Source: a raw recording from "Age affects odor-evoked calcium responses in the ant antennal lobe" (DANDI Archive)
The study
The authors image odour-evoked calcium in the antennal lobe of living clonal raider ants (Ooceraea biroi), about two weeks or two months old (nurse-like or forager-like), to ask whether odour coding differs with age. Ants receive five general odorants or two alarm pheromones at 3% or 48%, or paraffin oil solvent.

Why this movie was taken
It is one recording of that collection, not chosen for what it shows and possibly uneventful: a 15-day-old worker (clonal line B; ie1-DsRed, ObirOrco-QF2, 15xQUAS-GCaMP6s) given 3% ethylpyrazine, a general odorant, triggered from 2.4 to 7.4 s. Two-photon GCaMP6s reports calcium in Orco-positive olfactory sensory axons in the glomeruli. Right lobe; up lateral, right anterior, though the picture may be rotated or mirrored. Top row: mean of 4 planes 25-70 µm deep; bottom: 4 planes 85-130 µm. Left: fluorescence; right: dF/F against the first 3 volumes (dark grey none, brighter a rise, darker a fall). 40 volumes, 1.21 s apart, 0-47.18 s; 0.385 µm pixels. Only 8 of 33 planes are used, so some glomeruli are missed. Frames are aligned in x and y only: depth shifts can give flicker or mottling, and bleaching slow dimming; neither is corrected.

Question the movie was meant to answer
Does fluorescence in the antennal lobe change around the odour pulse, and if so where, when and for how long?

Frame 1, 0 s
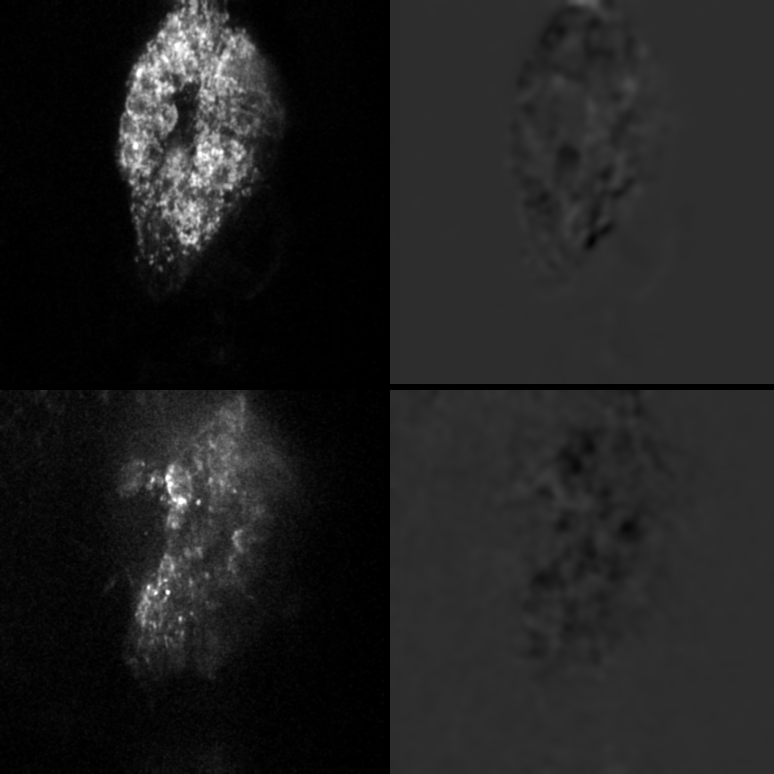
The axons of olfactory sensory neurons fill this antennal lobe, running in from the antenna and ending in glomeruli. In insects generally, each glomerulus gathers axons from neurons sharing a receptor type. Odorant opens receptor-Orco channels in the antenna, spikes travel down the axons, and calcium enters the terminals, driving transmitter release onto projection neurons and local interneurons. GCaMP6s brightens with that calcium, so it reports sensory input, not the lobe's output. Ethylpyrazine should therefore raise calcium only in glomeruli whose receptors it activates, unless its effect is broad or inhibitory.

The lobe is now at rest, 2.4 s before the trigger. Resting GCaMP6s fluorescence outlines tightly packed, rounded glomeruli in the shallow planes, arranged around a dark core with few labelled axons, probably a region occupied by other neurites or by unlabelled tissue. The deeper planes show sparser, dimmer terminals with a few bright puncta, partly because scattering weakens signal at depth.

The dF/F maps hold only faint mottling, with small patches slightly below baseline at both depths and no glomerulus clearly active. Because this volume is itself part of the baseline, those patches could be spontaneous fluctuation, but a slight depth shift explains them as well, so they set the noise level any odour response must exceed.

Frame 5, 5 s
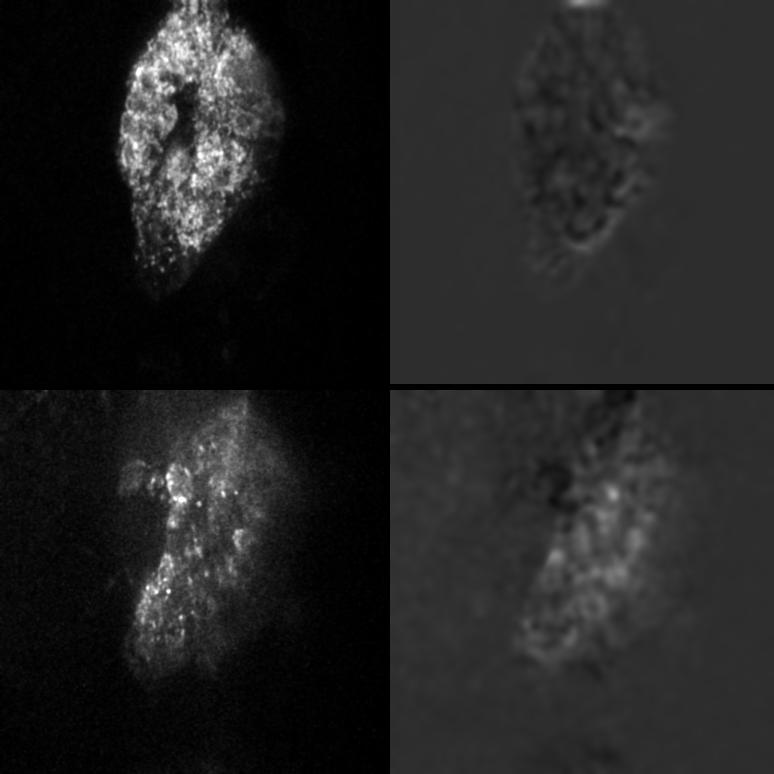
One glomerular site at the lobe's anterior edge is probably starting to receive odour-driven input, while a second, broader change in the deep planes could equally be movement of the brain. No glomerulus stands clear of the flicker in the first volume after the trigger, near 4 s. By 5 s the anterior site in the shallow planes, about 17 µm across and so perhaps one or two glomeruli, has risen by roughly 10%, while the neuropil around it stays level and most other shallow glomeruli are flat or slightly below baseline. That is what ethylpyrazine opening one receptor type would do: calcium rises only in the terminals of the neurons that carry it.

Deep GCaMP6s has also risen, across much of the neuropil, while the bright cluster of terminals at its posterior-lateral edge has dimmed. A rise this diffuse, paired with losses and with different puncta coming into view, suggests that the tissue has shifted in depth, perhaps as muscle or haemolymph moved the brain. A true response should persist in the same glomeruli and decline after the pulse ends.

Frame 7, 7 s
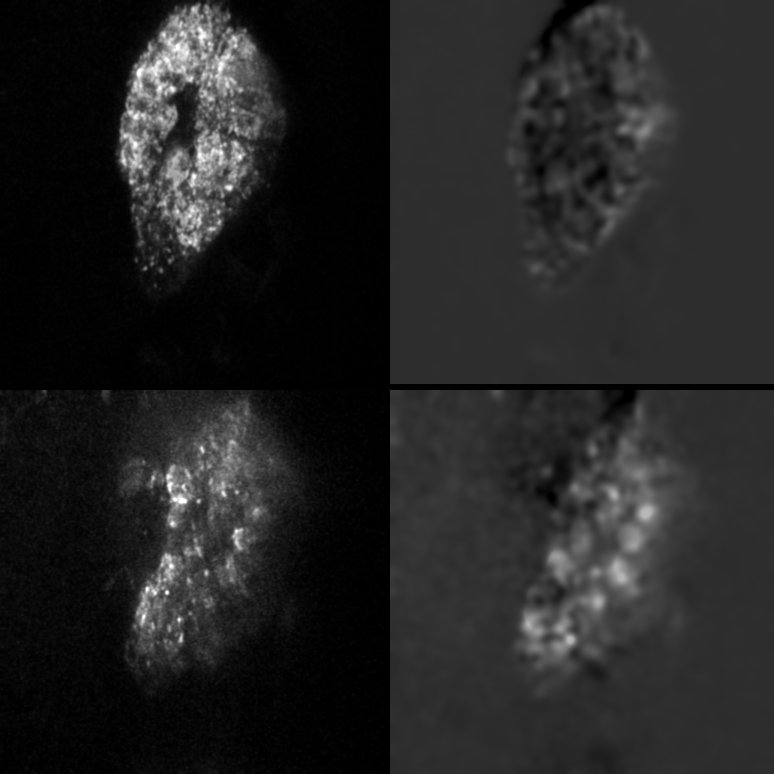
The case for odour-driven input has strengthened at the shallow anterior site, though the brain is probably moving as well. Its signal has more than doubled since 5 s, to over 20% above baseline, while the surrounding neuropil has gained only a few per cent. The rim and the centre of its ring-shaped glomerulus brighten together, by about 30% each, without a change in their contrast, as expected if calcium is filling fixed axon terminals during the pulse.

In the deep neuropil, the diffuse rise has resolved into several rounded, glomerulus-sized patches along the anterior side, with finer bright spots at the medial end. Some patches gained signal over successive volumes, which continued receptor firing and the slow GCaMP6s sensor could produce. Depth movement is at least as likely there: some deep patches change from ring-like to filled, another stands out farther laterally by 7 s, the posterior-lateral cluster stays below baseline, a dark rim has appeared along the shallow lateral edge, and mottling has grown at both depths. The pulse ends at 7.4 s: odour-driven calcium should then decline, whereas a lasting displacement would leave both gains and losses in place.

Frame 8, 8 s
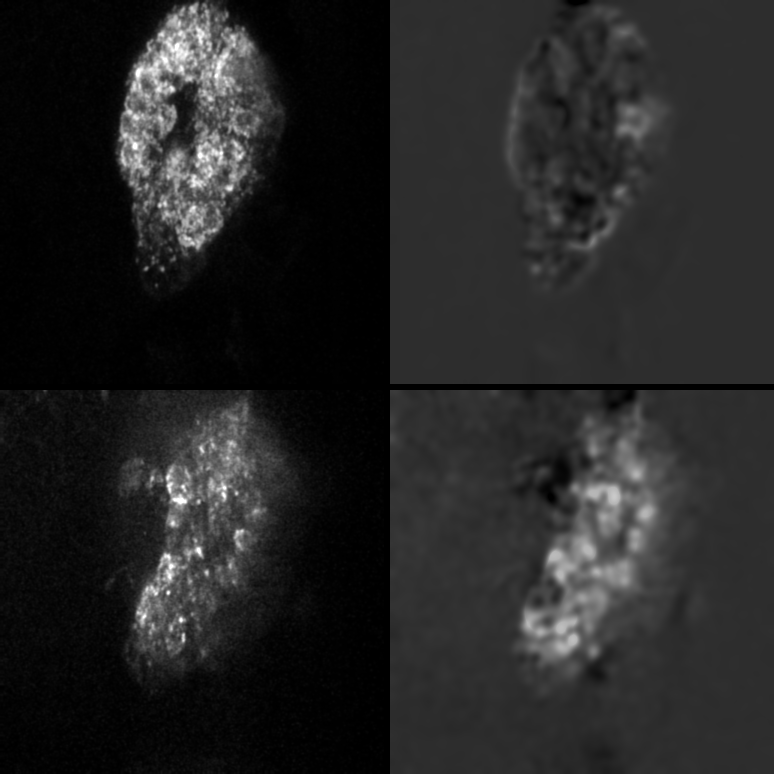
The antennal lobe has not yet returned to rest just after the pulse, but this volume points more strongly to brain movement than the last. In the deep neuropil, the gain now spreads through the centre and posterior-medial side, including a new hooked patch near the posterior-lateral cluster. Several rounded anterior patches have meanwhile shrunk, dimmed or changed outline, which weakens my argument at 7 s that they were steadily accumulating calcium. Glomeruli swapping brightness within one volume suggests that different terminals are moving into the imaged planes, and the shallow lobe agrees: its lateral dark rim has retreated while thin bright rims line its posterior and anterior-medial borders.

The shallow anterior patch has kept its place and strength through that change, so it remains the best candidate for ethylpyrazine-driven input. Its persistence is not yet evidence against a response, because GCaMP6s decays over about a second or more and odour may linger at the antenna.

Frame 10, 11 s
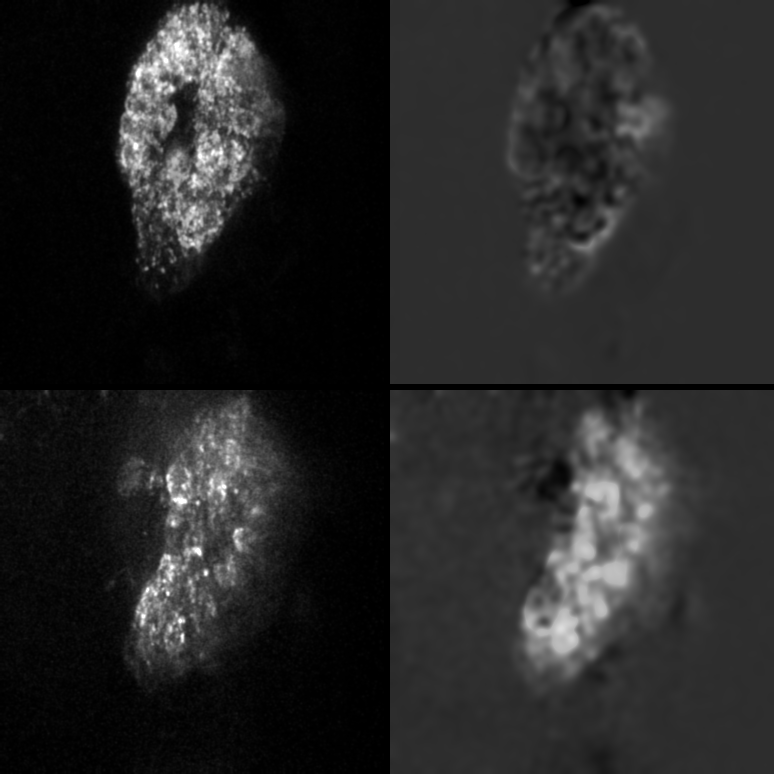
Two signals in the lobe now follow different courses. The shallow anterior site rose during the pulse and has levelled off at about 25% above baseline since 7-8 s, while deep GCaMP6s has kept rising after the pulse, roughly doubling between 7 and 11 s. That continued rise is the opposite of the decline I set as the test for odour-driven input. By 11 s, more than 3 s after the pulse ended, the gain spans nearly the whole deep neuropil. The hooked patch has thickened and patches at the centre and medial end have filled in, while the posterior-lateral cluster stays below baseline. Gains beside a loss fit a brain settling at a new depth, perhaps carrying brighter neuropil into the deep planes. Prolonged calcium entry remains possible, but a gain this broad would be unselective for one odorant.

Most shallow glomeruli remain flat or below baseline, so the anterior site is still the most confined candidate. Its plateau does not rule it out: odorant may linger at the antenna, and in Drosophila some glomeruli show prolonged calcium in receptor axons after the odour stops (PMC5960692).

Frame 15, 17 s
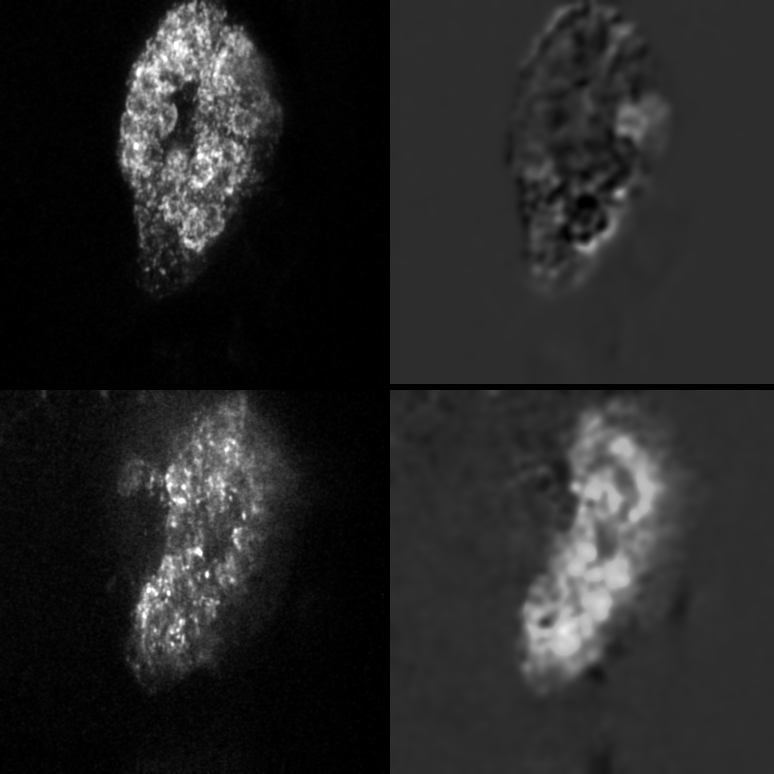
The lobe still has not returned to its pre-odour state nearly 10 s after the pulse. In the deep planes this fits a brain held at a new depth better than sensory axons still responding to a 5 s odour. The deep GCaMP6s gain reaches its highest average here, a little under 40%. Its central and medial patches hold their places, while separate spots along the anterior-lateral edge join into an arc by 16-17 s, probably as different terminals slide into the planes. The loss in the posterior-lateral cluster has partly eased. In the shallow lobe, an anterior-medial glomerulus has become a dark patch with a bright border, as expected if its edge has shifted, although inhibition or bleaching could also dim its centre.

The shallow anterior site stays at about 25% with no decline yet. Its ring-shaped glomerulus is clearer in the fluorescence, because the rim has gained more than the centre. Most of the brightening came before that change in contrast, so new tissue in view does not explain the rise. Sustained calcium in these axons is the better reading, with some depth shift added.

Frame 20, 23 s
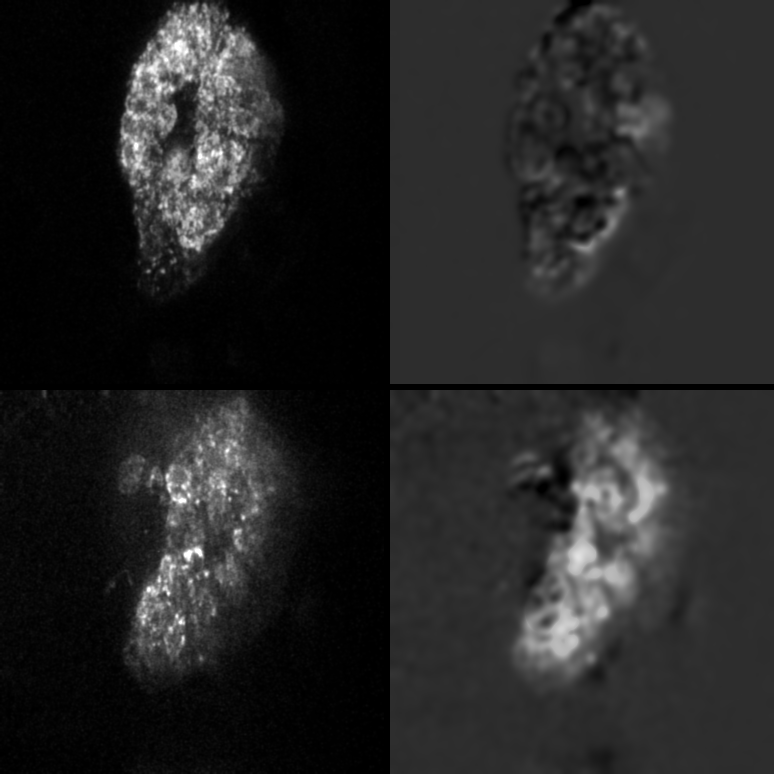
The anterior site's calcium and the deep gain may both be starting to subside about 15 s after the pulse, although the brain is still drifting through depth. Averaged over the deep neuropil, the gain has slipped from its peak near 17 s to about 30%. Within it, a compact group of bright terminals stands out at the posterior-central edge by 19 s and stays, the anterior-medial patches shrink by 23 s, and the loss beside the posterior-lateral cluster deepens unevenly, so the easing I noted at 17 s was temporary. Meanwhile that cluster resolves into small rounded profiles with brighter rims, resembling glomeruli in cross-section. Fluorescence changing shape as well as strength is better explained by new tissue entering the planes than by calcium changing in fixed axons.

The shallow anterior site is only slightly weaker, at just over 20% against about 26% at 17 s, and its ring is still well defined. A fall in brightness without a change in outline is what calcium slowly leaving the terminals would look like, but bleaching and depth flicker could each account for a step this small.

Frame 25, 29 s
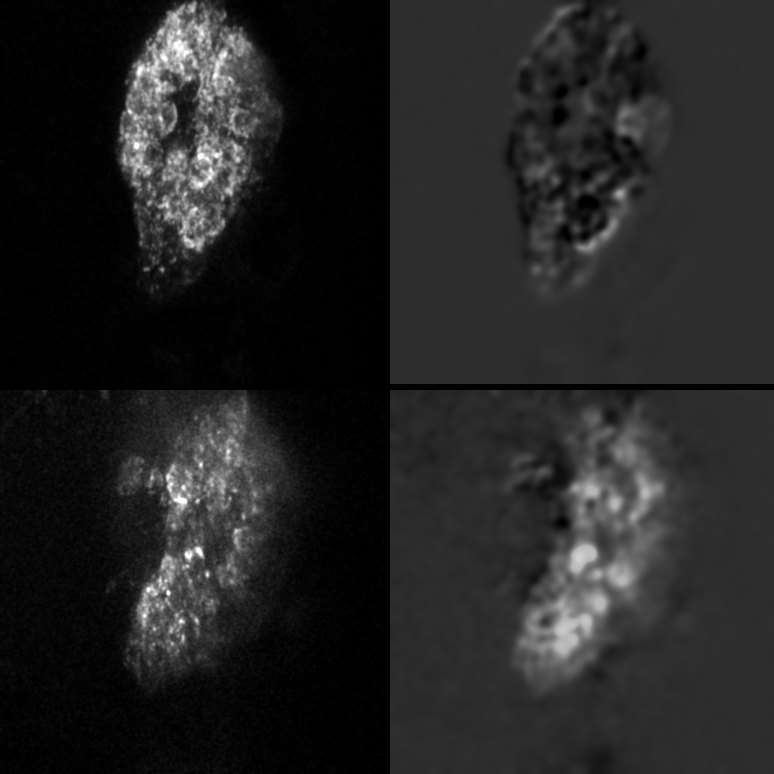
The odour-related site in the shallow lobe is fading unevenly about 20 s after the pulse, while the deep GCaMP6s gain continues the decline that began after 17 s. The part of the anterior site nearest the lobe edge falls to less than half of its earlier signal by 29 s. The ring-shaped glomerulus beside it dips near 25 s, recovers at 28 s and still holds about 20%. Its rim and centre keep nearly the same contrast, so this slow fall is not simply the ring leaving the plane. Two neighbouring glomeruli losing calcium at different rates would fit, though bleaching could contribute.

The deep gain thins further by 29 s: the anterior arc and the broad gain between patches fade most, while the posterior-central terminals stay bright. The loss beside the posterior-lateral cluster deepens to 25 s and, with some flicker, is shallower by 29 s. Opposite changes easing together suggest a partial return toward the starting depth, although slow calcium decay could contribute. In the shallow lobe, glomeruli beside the core and along the anterior and medial sides sharpen into rings by 28-29 s. In honeybees, labelled sensory axons branch mainly in the outer region of each glomerulus (PMC4148592), so a cut through its middle would look like this.

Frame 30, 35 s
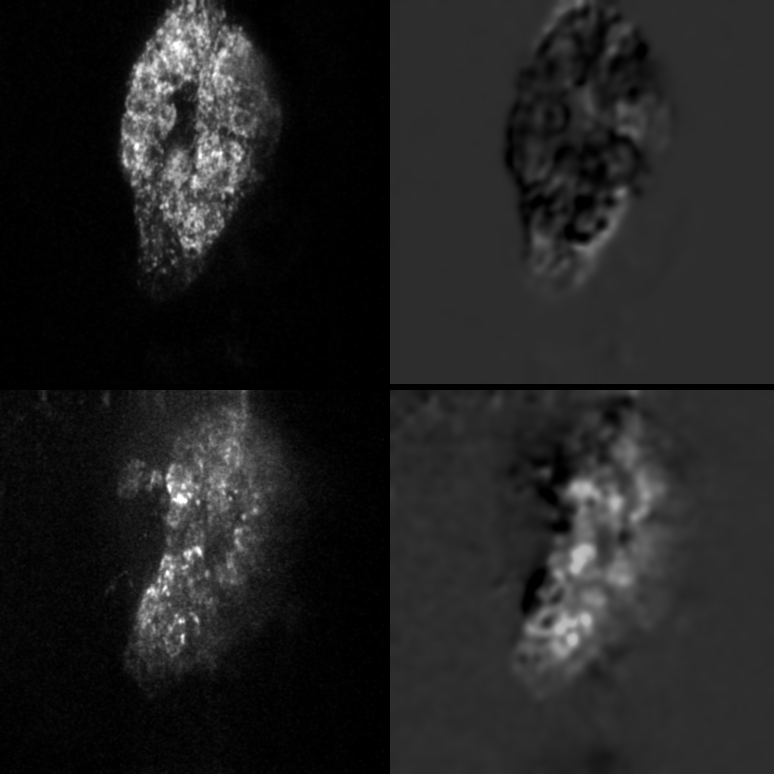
The brain probably jolts to a new depth at 35 s, after five seconds of near stillness; I see no new odour response. Until 34 s the deep gains and most shallow rings hold their places with only minor flicker. Then, within one volume, the shallow lobe darkens broadly while, in the deep planes, losses deepen along the posterior edge and beside the posterior-lateral cluster, and the medial and anterior gains thin.

Calcium falling in fixed axons would dim glomeruli without redrawing them. Instead, several shallow rings blur, and deep profiles change shape: a rounded, glomerulus-like outline fills out at the posterior edge and a ring of terminals appears medially. Late inhibition or less spontaneous firing could contribute to the dimming. The shallow anterior site loses about half of its remaining signal in the same step, from roughly 16% to 8%, so part of its brightness depends on depth. A drop of that size is still much smaller than the rise during the pulse. The deepening losses also show that the partial return toward the starting depth I suggested at 29 s did not continue.

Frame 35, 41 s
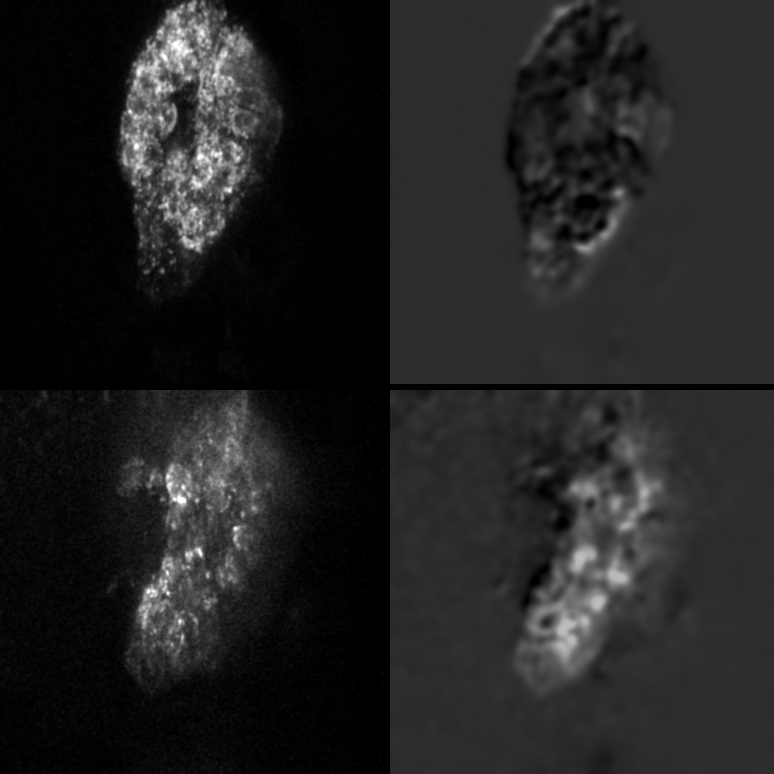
The antennal lobe is shuttling between depths from one volume to the next, with no sign of renewed odour input more than half a minute after the pulse. At 36 and 39 s the broad shallow dimming eases while the deep gains strengthen; at 38 and 40 s both reverse. So the 35 s change was not a lasting jolt to a new depth, as I suggested, but probably one swing of a repeated movement. Muscle contraction or haemolymph pulsation could drive it, but sampling every 1.21 s is too sparse to give its rhythm.

GCaMP6s calcium signals would be unlikely to swing up and down this quickly across most glomeruli. By 41 s the deep medial gain is strong again and the posterior-edge loss is smaller, while the shallow lobe stays mostly below baseline, where bleaching may contribute. The shallow anterior site brightens and fades with these swings, between about 7% and 16%, while its ring stays clear throughout. Even at the low points it remains above baseline, so the swings ride on a signal that has slowly declined since the pulse.

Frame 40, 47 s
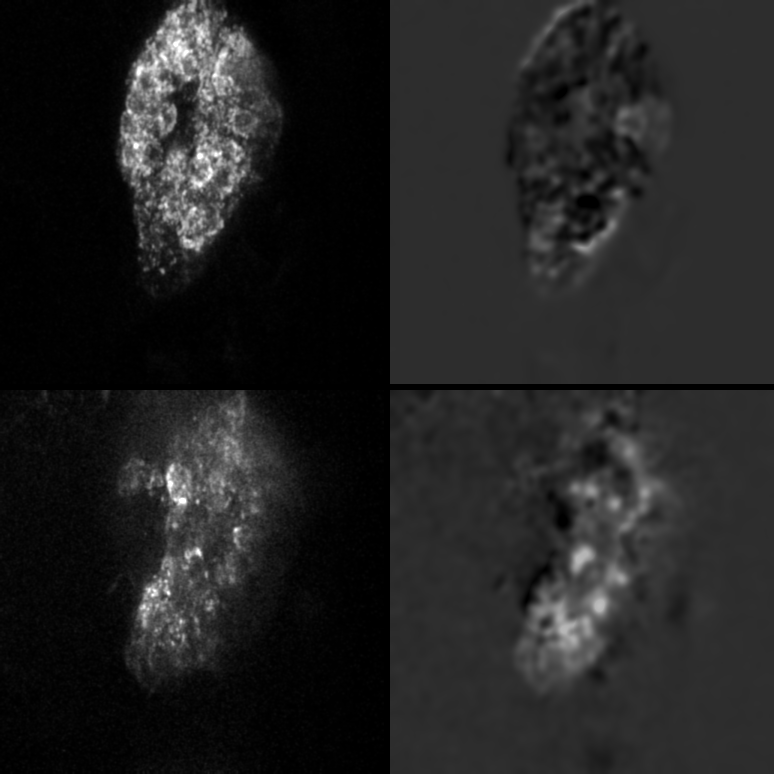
The lobe ends the recording displaced from its starting depth, with one shallow anterior site as its probable odour response and no other change that I can separate from movement. The broad swings of 35-41 s have eased. Smaller ones continue: beside the deep posterior-lateral cluster, bright streaks and a deeper loss appear together at 44 s and the streaks fade by 47 s, while two anterior-medial patches blur or dim at different times, as expected if terminals are sliding through the planes.

The deep gains and posterior-edge losses are still present about 40 s after the pulse. Receptor neurons can outlast a stimulus, but paired gains and losses this long-lived fit a shift away from the three-volume baseline better. Bleaching may add to the shallow dimming.

The shallow anterior site has settled at about 10%, less than half of its plateau, with its ring as clear as before. It rose within the pulse, held for roughly 12 s and then declined over tens of seconds, so a slow ethylpyrazine response is likely there, although its incomplete return may also reflect the lobe's displacement. Glomeruli outside these planes remain untested.

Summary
Olfactory sensory axons bring odour information from the antenna into the antennal lobe, where GCaMP6s reports calcium in their terminals, the lobe's input. At 0 s the axons were near rest and outlined packed glomeruli around a sparsely labelled core. After the ethylpyrazine trigger at 2.4 s, one site at the anterior edge of the shallow planes, about 17 µm across, rose to over 20% by 7 s, held about 25% to 20 s, then declined slowly to about 10% at 47 s. Its ring-shaped glomerulus brightened during the pulse without changing outline, so it is probably an odour response. The deep neuropil behaved differently. Its broad gain began by 5 s, kept growing after the pulse ended at 7.4 s, peaked near 17 s and thinned but never disappeared. Nearby terminals lost signal, and glomeruli were redrawn, with broad swings at 35-41 s. That part probably reflects the brain moving through depth, with bleaching possibly dimming the shallow lobe.

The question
The movie answers this in large part. Fluorescence changes around the pulse at both depths, and the shallow anterior site probably responds to ethylpyrazine: it starts by 5 s, within the pulse, plateaus from 7 to 20 s and fades over tens of seconds. Other recordings support this. The same site rose with similar timing in a second ethylpyrazine trial of this ant, and a weaker rise of about 10% appeared at the anterior edge in another ant, with a less clear one in a third. Selectivity is less certain, because a weaker rise also appeared near there when this ant received alarm pheromone. The deep gain is probably not odour-driven: it began much later in the second trial and was absent in the two other ants. Against a pure calcium reading of either signal are the redrawn glomeruli (17 and 35 s) and the swings. No solvent trial was compared, and eight planes cannot show absence of a response elsewhere.

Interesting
1. The brain's apparent movement begins around the pulse. The ant may be moving its antennae or mouthparts in response to odour or airflow, or the timing may be chance. Confidence is low. Filming the ant during repeated odour and paraffin-oil trials, with depth tracked in all 33 planes, would test this.

2. The anterior site stays raised long after a 5 s pulse (8, 17 and 47 s), and its outer part fades more than the ring-shaped glomerulus. Lingering odorant, continued firing or slow calcium clearance could sustain it; some Drosophila receptor axons also respond beyond odour offset (PMC5960692). Confidence is moderate for a response and low for the cause of its length. Repeated trials, a dose series, solvent controls and depth-corrected signal from the whole glomerulus would separate these.

3. Several glomeruli appear as bright rings with dimmer centres (17 and 47 s). Sensory axons may end mainly in an outer shell, leaving the centre to other neurites, as in honeybees (PMC4148592). Confidence is moderate for the rings and low for the layering. High-resolution stacks of fixed brains, with labelled projection neurons and synapses, would test it.

